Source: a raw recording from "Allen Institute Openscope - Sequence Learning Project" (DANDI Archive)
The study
Head-fixed mice on a running wheel passively watch three 2 s greyscale natural movie clips (A, B, C) while two-photon microscopy images several visual cortical areas. Random-order sessions come before and after training sessions, in which A-B-C repeats for 50 min, followed by 20 min of random order.

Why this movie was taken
It is one of many recordings, collected to compare activity across areas, depths and stages of training; this excerpt was not chosen for what it shows. It is from a training session, repeats 304-314 of 500, 30 min in, with three earlier training sessions on record. Mouse 686385 (female, 167 days, Cux2-CreERT2;Camk2a-tTA;Ai93) has GCaMP6f in upper-layer excitatory neurons, brighter when a cell fires. Primary visual cortex, 175 um deep, one plane. Left: fluorescence. Right: dF/F against each pixel's median in this clip, 0% black to +60% white, so steady brightness is not shown there; flickering speckle is noise. Four raw frames are averaged per frame (about 0.42 s), so fast events are blurred; motion-corrected and smoothed. Pixels 1.2 um; 0 to 59.26 s. A starts at -1.2 s, B at 0.8, C at 2.8, then every 2 s in that order without gaps. Running speed is about 0 until the last 3 s bin (9 cm/s).

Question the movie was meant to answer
Which cells change brightness during the repeated sequence, when, and does any activity relate to particular clips or to running?

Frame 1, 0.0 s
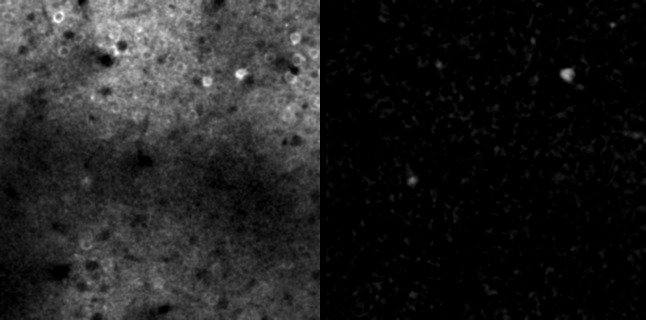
These are layer 2/3 pyramidal neurons of primary visual cortex. When they spike, calcium enters through voltage-gated channels, binds GCaMP6f and brightens the cell within tens of milliseconds; the signal then fades over several hundred milliseconds as calcium is cleared. The indicator is mostly kept out of the nucleus, so many somata appear as rings within a haze of labelled dendrites and axons. The round dark gaps are probably vessels and unlabelled cells, and the broad dim band is probably the shadow of a surface vessel, which makes weak activity there harder to detect.

Each neuron normally responds to particular features in its small part of the visual field, so a clip should recruit a sparse set of cells. With A-B-C already repeated hundreds of times, the test is whether any cell returns at the same point every 6 s, or instead fires irregularly or with running.

Now, about 1.2 s into clip A with the mouse still, activity is sparse. One soma is well above its median, and a second, fainter one in the dim band has a short process, possibly a dendrite, sharing its signal. Several bright rings are absent from dF/F, so their brightness is close to their usual level. One frame cannot tie either active cell to A.

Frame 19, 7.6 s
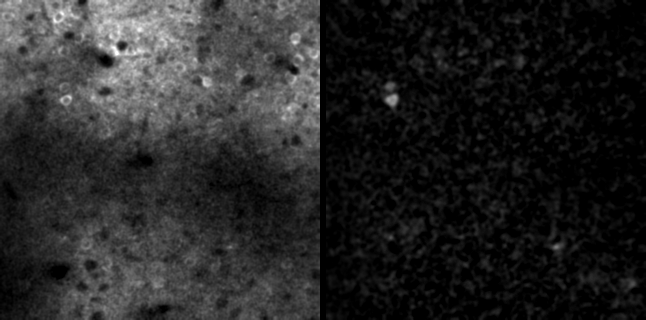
Different sparse sets of neurons fire in brief, separate episodes while the mouse stays still. The strong soma from 0.0 s, which lies beside a dark gap, peaks at 0.4 s (1.6 s into A) and is near baseline by 1.3 s, as expected once firing stops and calcium is cleared. It fires again 1.3 s into B (2.1 s), but is quiet late in the next A. Late in B (2.5 s), a small bright spot shares its signal with a thin process, probably a dendrite carrying local calcium entry or back-propagating spikes.

A compact soma fires late in C (4.2 s). Two neighbouring somata then take over: one at 4.6 s, as C ends, and its bright-ringed partner at 5.0 s, together with a compact soma far away in the lower tissue. Late-C features probably start this.

The dim-band soma fires strongly 0.7 s into A (5.5 s), with a cell at the lower edge, and has nearly faded by 6.7 s. Its weak signal 1.2 s into the previous A fits the tail of a similar response, so it is the first candidate for sequence-locked firing, but one return could be chance. Now, 0.8 s into B, two adjacent somata are active, possibly through shared input. The faint, widespread rise could be neuropil activity or slight tissue movement.

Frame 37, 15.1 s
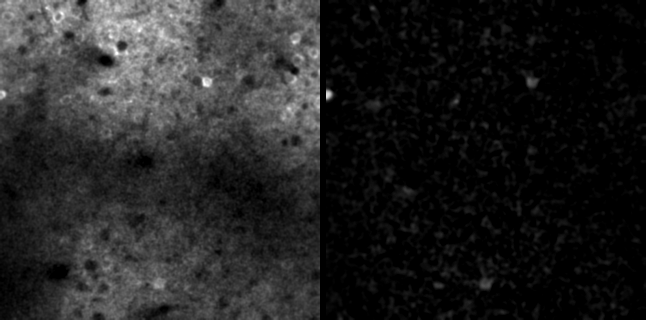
Upper-layer firing keeps moving from one sparse set of pyramidal cells to another, with the mouse still at rest, but several cells now return at the clip phase they had before. The compact soma seen late in C fires again 1.3 to 1.7 s into C (10.1 and 10.5 s). The neighbouring pair and the compact lower-tissue soma fire again at the C-to-A change (10.9 s). The dim-band soma follows 0.5 s into A (11.3 s), more weakly than before, and the soma beside the dark gap 1.4 s into A (12.2 s). A soma close to the pair has fired 1.2 to 1.5 s into all three B clips (2.1, 8.0 and 14.3 s). Each case rests on two or three cycles, but together they favour drive by clip features.

Other firing is less regular. The adjacent pair active early in B at 7.6 s shows no return in the next B. A soma beside a vessel is strongest 1.6 s into B (8.4 s) and already fading at the B-to-C change, so late-B input is likely. Another soma fires in C at 10.1 s and weakly now, but also in A at 11.8 s. The faint widespread rise recurs mid-B at 13.9 s (about 3%), possibly clip-driven neuropil, though noise or movement remains possible.

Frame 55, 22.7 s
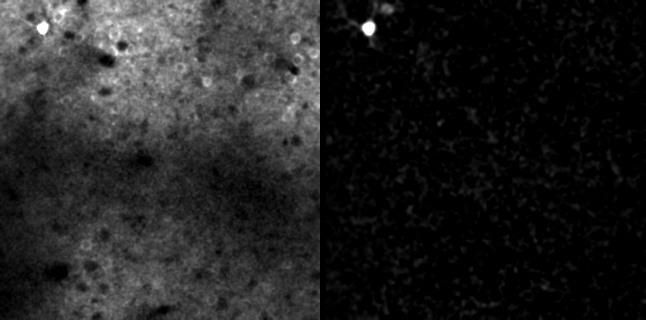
Firing gathers into groups of pyramidal cells that are active about 0.9 s into A (17.7 s) and 1.4 s into B (20.2 s), with near-silence at the A-to-B change (18.9 s). The A group includes the dim-band soma, the lower-edge cell and a triangular soma pressed against the round soma beside the dark gap. The triangular cell is among the strongest and also brightens thin radiating processes, suggesting calcium entry in dendrites, probably through back-propagating spikes. The round soma follows at 18.1 to 18.5 s, late in A, and fires again at 20.2 s. These neighbours therefore have different timing, and the round one is active in late A and mid-B as in the first cycle.

The neighbouring pair flares at the C-to-A change (16.8 s) and begins again now, 1.9 s into C, with processes around its stronger member. The compact late-C soma fires at 16.4 and 22.3 s, its third and fourth C clips in a row, and has faded now. The small spot near the dim band brightens late in B again (20.6 s). The cells active early in C at 15.1 s do not return at 21.4 s. Repetition at these phases favours clip features over spontaneous co-firing. Running cannot explain these changes, as the mouse remains still.

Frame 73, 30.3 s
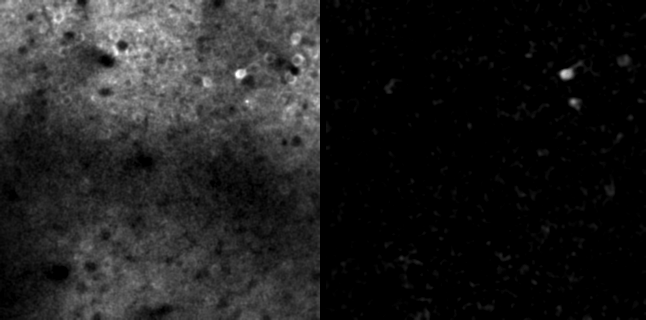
The neighbouring pair fires around the C-to-A change for the fifth time in a row, a clear sign of sequence-locked firing. The soma that flared at the end of C (22.7 s) stays bright at 23.1 s, fades by mid-A, is silent through B and mid-C, then fires strongly at 28.6 s, just before A begins, and at 29.0 s. Its weaker neighbour fires both times, and the compact lower-tissue soma brightens just after A begins (23.1 and 29.0 s). Late-C features probably drive the onset, but the fixed order cannot rule out anticipation of A.

The round soma beside the dark gap peaks 1.6 s into A (24.4 s), fades, and fires again 1.3 s into B (26.1 s). It is quiet by 27.7 s and returns now, 1.5 s into A, with a process sharing its signal. Features in both clips probably drive it.

The dim-band soma and the lower-edge cell fire together early in both A clips (23.5 and 29.4 s), so the dim-band silence late in A is expected; a weaker rise follows early in B at 25.2 s. The small spot with a process flares again 1.7 s into B (26.5 s), in the same place as at 2.5 and 20.6 s, so it is probably one dendrite. The mouse remains still, so running explains none of this.

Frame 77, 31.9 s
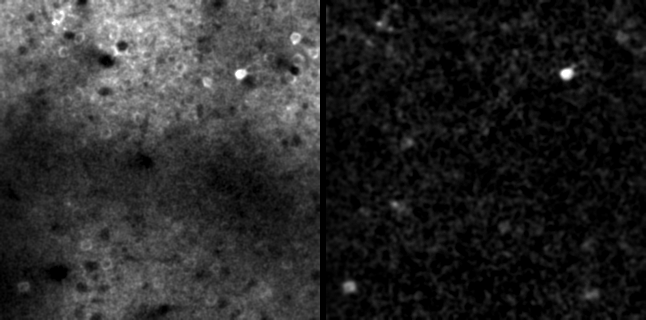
The round soma beside the dark gap again fires in both A and B. Its calcium signal fades after 30.3 s and is near baseline by 31.1 s, then jumps to its strongest level of this interval at 31.9 s, 1.1 s into B. This is new firing rather than slow clearance, and it comes near the phase of its B responses at 2.1, 20.2 and 26.1 s. Features in both clips therefore probably drive the cell, rather than bursts at random times.

Between those bursts other neurons take turns. The active soma near it is silent by 30.7 s, when a cell at the edge of the dim band brightens briefly. A bright-ringed soma far away then flares 0.3 s into B (31.1 s), probably from late-A or B-onset input, and has mostly faded by 31.9 s, as a short burst would.

The widespread rise begins around 31.5 s and reaches about 3% above the field's usual level at 31.9 s. It has come near this mid-B phase in most earlier cycles, including 13.9 and 19.8 s. This favours clip-driven neuropil, though tissue movement remains possible. The mouse is still at rest.

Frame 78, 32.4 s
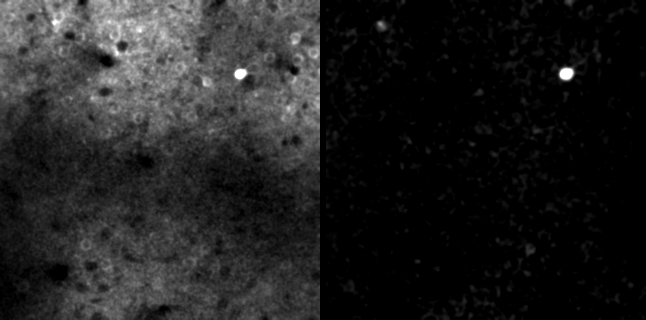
The round soma beside the dark gap keeps firing, or has fired again, 1.6 s into B. Its signal grows and fills the whole cell body even as the surrounding tissue dims, so the burst that began near 1.1 s probably added calcium faster than the cell could clear it. Its B response is now as strong as its A responses.

The rest of the field falls by about 5% within 0.4 s. The widespread mid-B rise vanishes, and the weakly active somata in the lower tissue, including the clear one near the lower edge, almost disappear. The resting rings and dark gaps keep their usual arrangement, so there is no sign of a shift in depth large enough to explain this. A similar fall followed the mid-B rise at 20.6 s. The drop is therefore better explained by clip-driven neuropil and weakly active cells losing input together, since GCaMP6f can lose part of its signal this fast. In other mouse V1 work, visually evoked neuropil signals are more reliable than those of single somata (PMC5519560), which fits a field-wide signal that recurs with the clip. A very small depth change cannot be excluded.

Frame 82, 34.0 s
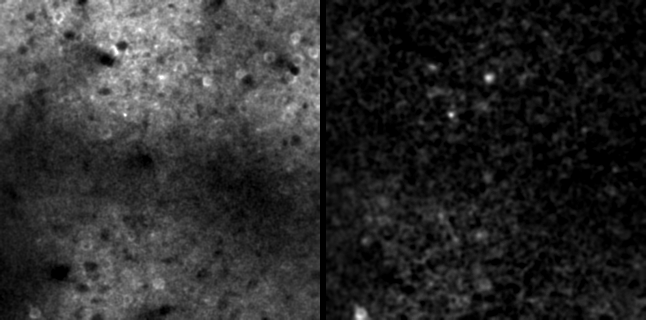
The round soma beside the dark gap stops its burst and clears its calcium. Its signal drops sharply by 32.8 s, as C begins, is faint at 33.2 s and near baseline by 33.6 s, when its ordinary ring is visible again. The cell is therefore still in the plane, and this fade is consistent with GCaMP6f decay rather than loss through movement.

The soma at the edge of the dim band that flickered at 30.7 s is active again. It brightens at 32.8 s, too early for a response to C, so late-B input is more likely. It stays lit through 33.6 s, suggesting continued spiking, and is almost gone by 34.0 s. Now, 1.2 s into C, the compact late-C soma fires for the sixth C clip in a row, which supports drive by features of that clip. A tiny spot that may be a dendrite and another cell at the lower edge are active with it, with a faint process in the lower tissue.

A widespread rise appears abruptly and reaches about 4%, more than the mid-B rise of this cycle. Smaller rises of 1 to 2% came around the ends of earlier C clips, so the field may have a second preferred phase, which need not weaken the mid-B one. Neuropil, noise or movement could each contribute. The mouse is still at rest.

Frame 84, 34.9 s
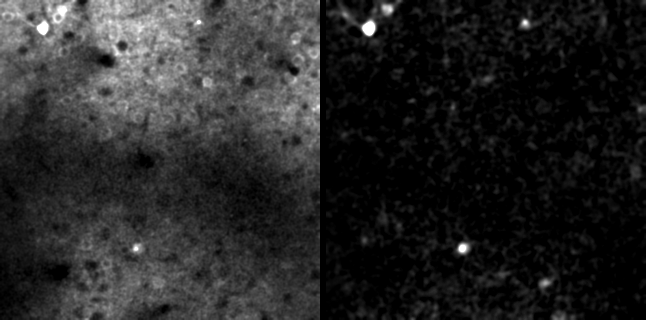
The neighbouring pair fires around the C-to-A change for the sixth time in a row, strong support for sequence-locked activity. One soma becomes the brightest in the field at 34.9 s, only 0.1 s into A, together with its close ring-shaped neighbour and a thin process, probably a dendrite. It was already partly raised 1.7 s into C (34.5 s), so the response starts before A can drive it. Late-C features fit best, though anticipation of A is possible. The compact lower-tissue soma lights up with the pair, as at every earlier change, which suggests shared input.

A different set fired late in C: the compact late-C soma strengthened at 34.5 s with a lower-edge cell, a dim-band soma and a soma with a process. All are faint or near baseline by 34.9 s. The widespread signal falls by about 3% at the same time. The pattern of resting rings begins to differ slightly from usual here, so a small tissue shift may exaggerate this handover. The mouse remains at rest.

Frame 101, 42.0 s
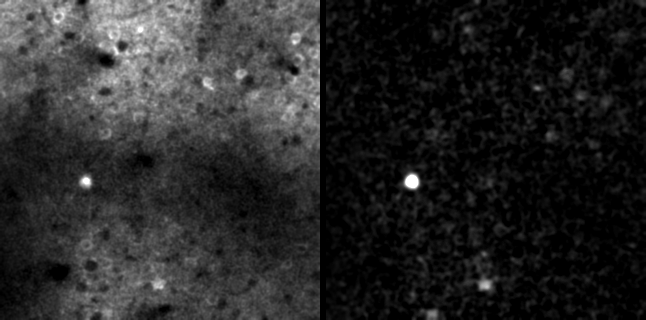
The neighbouring pair only partly repeats at this C-to-A change. The weaker neighbour lights up as A begins (40.8 s) and is still active at 41.2 s, but the stronger soma stays near baseline in both samples and the compact lower-tissue soma is silent too. The stronger soma's 6 s locking is therefore reliable but not perfect.

The triangular soma beside the dark gap fires 0.9 s into A (35.7 s) and is fading at 36.1 s, while its round neighbour skips this late A. The round soma then fires strongly 1.4 s into B (38.2 s), so its B response does not need an A response first. The lower-edge cell fires early in A at 35.3 s, with a long process, and again at 41.2 s, but also in B at 38.2 s. The compact late-C soma returns once more (40.3 s).

The dim-band soma skips early A at 35.3 s, fires 0.2 s into B (37.0 s) and weakly in C (39.5 s), then very strongly from 41.2 s, 0.4 s into A, so early A is its usual but not its only phase. The field-wide signal falls about 5% below usual at 36.1 s, late in A, and rises to about 3% at 40.8 s. The ring pattern is least stable at 34.9 to 36.6 s, so movement adds to that dip, although a low late in A recurs in other cycles. The mouse remains at rest.

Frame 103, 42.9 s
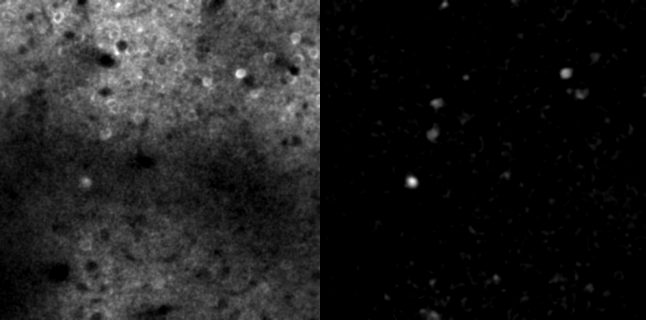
Late A recruits a brief group of pyramidal cells, and the round soma beside the dark gap is again among them. The triangular neighbour was active first, at 41.6 s; the round soma then fires strongly at 42.4 s, 1.6 s into A. It has now done so late in six of the eight A clips (0.4, 12.2, 18.5, 24.4, 30.3 and 42.4 s), which makes late-A drive likely, although it also fires in mid-B.

At the same moment a ringed soma at the upper edge of the dim band flares with short processes radiating from it, probably dendrites filling with calcium. A small dim-band soma that also fired late in the previous A (36.6 s) brightens too, with a separate thin process. By 42.9 s, only 0.1 s into B, these signals have fallen sharply, as short bursts would. A soma near the ringed cell is now weakly raised, too early for much B input.

The strong dim-band soma fades more gradually from 42.4 s, as expected after a larger burst. The field-wide signal falls by about 3%, as it tends to do around the end of A, and the ring pattern is stable, so movement need not explain the fades. The mouse remains at rest.

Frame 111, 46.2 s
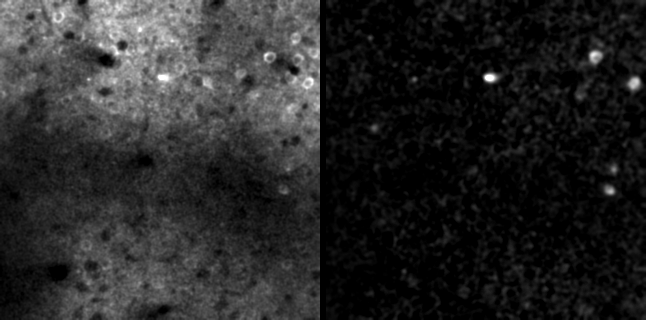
The round soma beside the dark gap fires again in mid-B. It and its triangular neighbour are moderately active at 43.3 s and at baseline by 43.7 s; the round soma then peaks at 44.1 s, 1.3 s into B, and is near baseline by 45.0 s. This is a separate burst from its late-A one, which supports drive by features in both clips. The strong dim-band soma brightens again at 43.3 s before fading, so simple clearance of its A burst is not enough; it probably kept spiking.

Activity then passes through different sets. Several somata and small spots brighten late in B (44.6 s), including the spot near the dim band that has flared at this phase in most cycles. The soma at the far edge of the dim band jumps to strong signal at 45.0 s, 0.2 s into C, so late-B input is likely. It stays lit at 45.8 s, suggesting continued spiking, and is fading now.

Now, 1.4 s into C, the compact late-C soma is active for the eighth C clip in a row, so its preference for mid-to-late C is well supported. Two ringed cells fire with it; one had fired late in B and returned to baseline. The mouse remains at rest.

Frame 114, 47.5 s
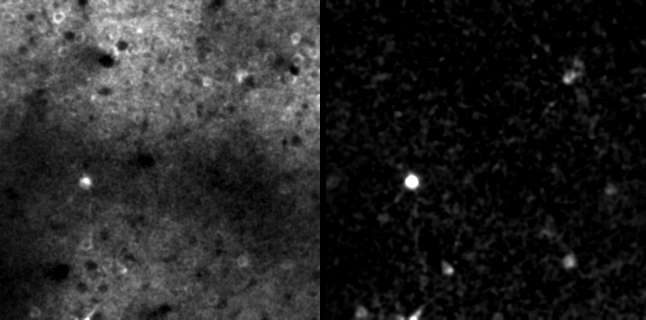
Activity in layer 2/3 changes hands across the C-to-A boundary, with a near-silent gap between two sparse sets of pyramidal cells. The compact late-C soma dims by 46.7 s, 1.9 s into C, and is at baseline by 47.1 s. The two ringed cells are lost even faster, as a soma in the lower tissue brightens. By 47.1 s, 0.3 s into A, almost the whole field is near or below its median. The ring pattern is stable, so this is probably a real lull.

The neighbouring pair is only weakly raised at 46.7 s, and the compact soma that usually joins it stays silent, so their response fails for a second cycle.

At 47.5 s, 0.7 s into A, the usual early-A set appears. The dim-band soma jumps from near baseline to the strongest signal in the field, probably through a burst of spikes driven by early A. The lower-edge cell flares with a thin process, probably a dendrite, and the triangular soma beside the dark gap fires. All three have fired at this phase in several earlier cycles. The lower-tissue soma from 46.7 s also reappears. The round soma beside the gap, which fires later in A, is still quiet. The mouse is still at rest.

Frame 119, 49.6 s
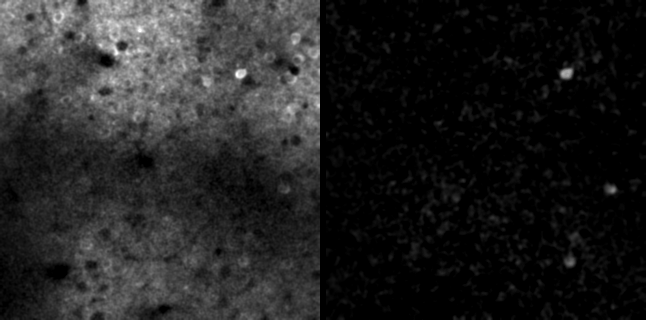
The round soma beside the dark gap repeats its late-A response, now well supported as sequence-locked activity. The weaker signal there at 47.5 and 47.9 s came from its triangular neighbour, the early-A cell. The round soma fires strongly at 48.3 s, 1.5 s into A, with a short attached process brightening too. It has now fired late in seven of nine A clips. Its signal falls through B onset to a low at 49.2 s, then rises again at 49.6 s, 0.8 s into B, so features in both clips probably drive it, though prediction of B cannot be excluded.

The dim-band soma that burst early in A stays strong through 48.3 s, then fades to near baseline by 49.2 s, as expected if spiking stopped and calcium was being cleared.

A lower-tissue soma active at 47.5 s vanishes and returns weakly at 49.6 s. The surrounding rings look unchanged at both times, so weak firing is as likely as a depth shift. The soma at the far edge of the dim band keeps a low, steady signal from 48.8 s, possibly sparse spiking after its long burst in C. The mouse remains at rest.

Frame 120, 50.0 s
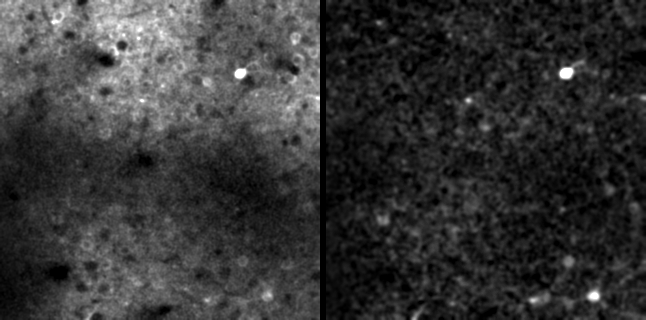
The round soma beside the dark gap fires much harder as B proceeds, and its calcium signal now fills the cell body 1.2 s into B. A thin process attached to it, probably a dendrite, brightens too, consistent with spikes propagating back from the soma. This rise far exceeds that of the surrounding tissue, so a new or intensified burst is likely. It is the seventh such response in nine B clips, all 1.1 to 1.6 s after B begins, so the cell has a repeated mid-B response as well as its late-A one.

A soma near the lower edge, which had brightened mid-B at 2.1 and 44.1 s, now lights up abruptly, along with weaker neighbours, a separate process and a small spot higher up. The whole field rises by about 8%, by far its largest mid-B rise so far. All parts of the field brighten, while the pattern of rings and gaps stays as usual, so strong clip-driven neuropil activity fits better than a depth shift, although a rise this large may also include a change in brain state. The mouse is still at rest.

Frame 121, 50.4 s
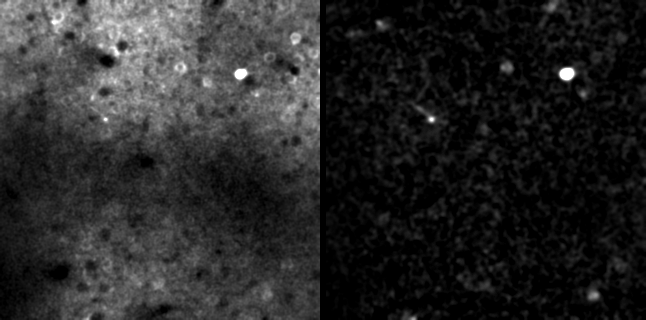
The round soma beside the dark gap sustains or extends its burst 1.6 s into B, with its signal still filling the cell body as the surrounding tissue dims. The same happened at 32.4 s, again 1.6 s into B, which supports a repeated mid-to-late-B response. Its attached process is no longer visible although the soma stays bright; calcium may clear faster from the thin dendrite than from the soma.

Near the upper edge of the dim band, the small spot and a thin process leading from it flare within 0.4 s. This is probably a dendrite filling with calcium, through local input or back-propagating spikes. It lies in the same place each time and has flared late in most B clips (2.5, 8.4, 20.6, 26.5, 37.8 to 38.7 and 44.6 s before now), though not at 32.4 s, so late-B drive is well supported.

The cell near the lower edge and its neighbours fade along with the widespread signal, which falls from about 8% to 2%, as after earlier mid-B rises. The ring pattern does not change beyond its usual variation, so these cells probably fire less rather than leave the plane. The mouse is still at rest.

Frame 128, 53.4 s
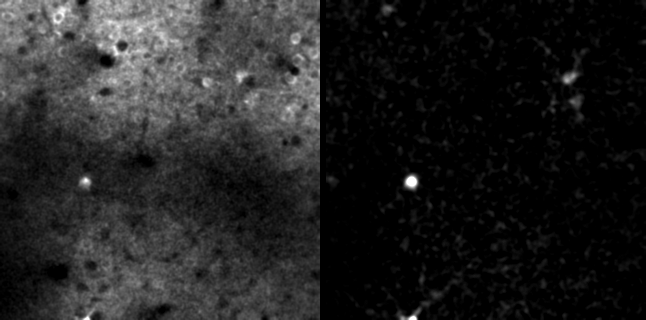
The early-A group of pyramidal cells returns again. At 53.4 s, 0.6 s into A, the dim-band soma is among the strongest signals, the lower-edge cell flares with a thin process, and the triangular soma beside the dark gap is moderately active. The same combination came at 17.7, 23.5, 41.2 to 41.6 and 47.5 s, so shared early-A features probably drive these cells. The dim-band soma was already rising at 53.0 s, so late-C input or anticipation could contribute.

Before that, the round soma beside the gap ends its B burst, fading at C onset and reaching near baseline by 51.3 s. A neighbour and a lower-tissue soma flare at 50.9 s, too early for C to drive them. The compact late-C soma fires at 52.1 and 52.5 s, its ninth C clip in a row, and has nearly faded by 53.0 s.

As A begins (53.0 s), the ringed, usually weaker member of the neighbouring pair bursts briefly. Its stronger partner and the compact lower-tissue soma stay near baseline for the third change running, although all three had fired together at the six changes before. The mouse remains at rest.

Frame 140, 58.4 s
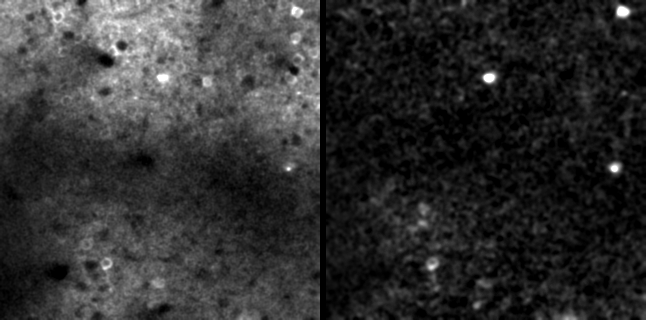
Running begins in the last 3 s bin, and activity rises from a quiet early C to a set of pyramidal cells that had mostly fired late in C at rest. At 58.4 s, 1.6 s into C, the compact late-C soma is strong for the tenth C clip in a row, with a small dim-band spot that has joined it in several earlier C clips. A soma near the tissue edge is the one strong cell not clearly active before. A ringed soma in the lower tissue, earlier active in B, is weaker. The widespread signal reaches about 5.5%, only slightly above the 4.5% seen late in C at rest. In other mouse V1 work, running increases the visual responses of pyramidal neurons (PMC5030095), but one bout cannot separate that from clip drive.

The round soma beside the dark gap breaks its run, staying near baseline through late A and all of B. Its triangular neighbour fired early in that A (53.4 to 53.8 s), so only one of the two failed.

The dim-band soma fades from 53.8 s to near baseline by 55.1 s, then fires 0.8 s into C (57.6 s), as it did more weakly at 39.5 and 51.7 s, so it may have a second, early-C phase. The small spot near the dim band flares late in B again (56.3 s). A ringed soma flares at 56.7 s, late in B, and clears over the next two samples.

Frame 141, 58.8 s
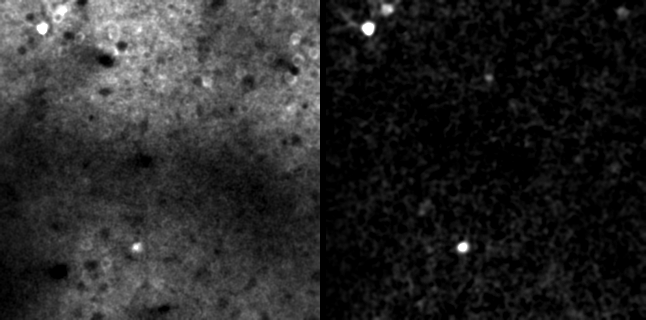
Both members of the pyramidal pair fire again around the C-to-A change, after three changes with only the weaker neighbour or very little signal. As A begins, one soma jumps from baseline to very strong signal, its close neighbour brightens less, and thin processes nearby, probably dendrites, light up too. The compact lower-tissue soma fires with them. Across ten changes, this soma has lit up each time the stronger pair member fired strongly (seven) and stayed silent each time it did not (three), so the two probably share an input that is sometimes missing. In earlier cycles the pair began before A, so late-C features remain the likely drive, although early A may prolong the response.

The late-C group gives way: the compact and tissue-edge somata drop to faint signal, while the small dim-band spot and lower ringed soma nearly vanish. The wider field dims by about 3%, but the ring pattern is as usual, so clearance after brief bursts is the simplest reading. The pair's earlier firing at rest means running is not required.

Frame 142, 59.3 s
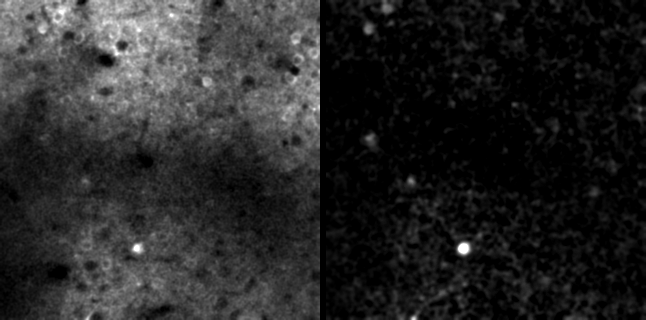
The pyramidal pair active around the C-to-A change stops or greatly reduces its firing, as it has by this phase in earlier cycles, while the compact lower-tissue soma that lit up with it stays strong 0.5 s into A. GCaMP6f should have lost much of its signal in this time, so that soma probably keeps spiking. It shares its onset with the pair but not its duration, and it also outlasted the stronger cell at 35.3 s, when the mouse was at rest. The pair's thin processes also fade, as a short burst would. The ring pattern of the upper tissue changes slightly as the mouse runs, so movement may exaggerate the drop.

The lower-edge cell brightens abruptly, with a faint possible process. It has now fired early in nine of the ten A clips whose early phase was recorded, so early-A drive is well supported even though it sometimes fires in B. Two dim-band somata rise weakly; the one at the usual early-A position is far weaker than in the last three cycles. The lack of a broad surge gives no clear sign of general running-driven activation.

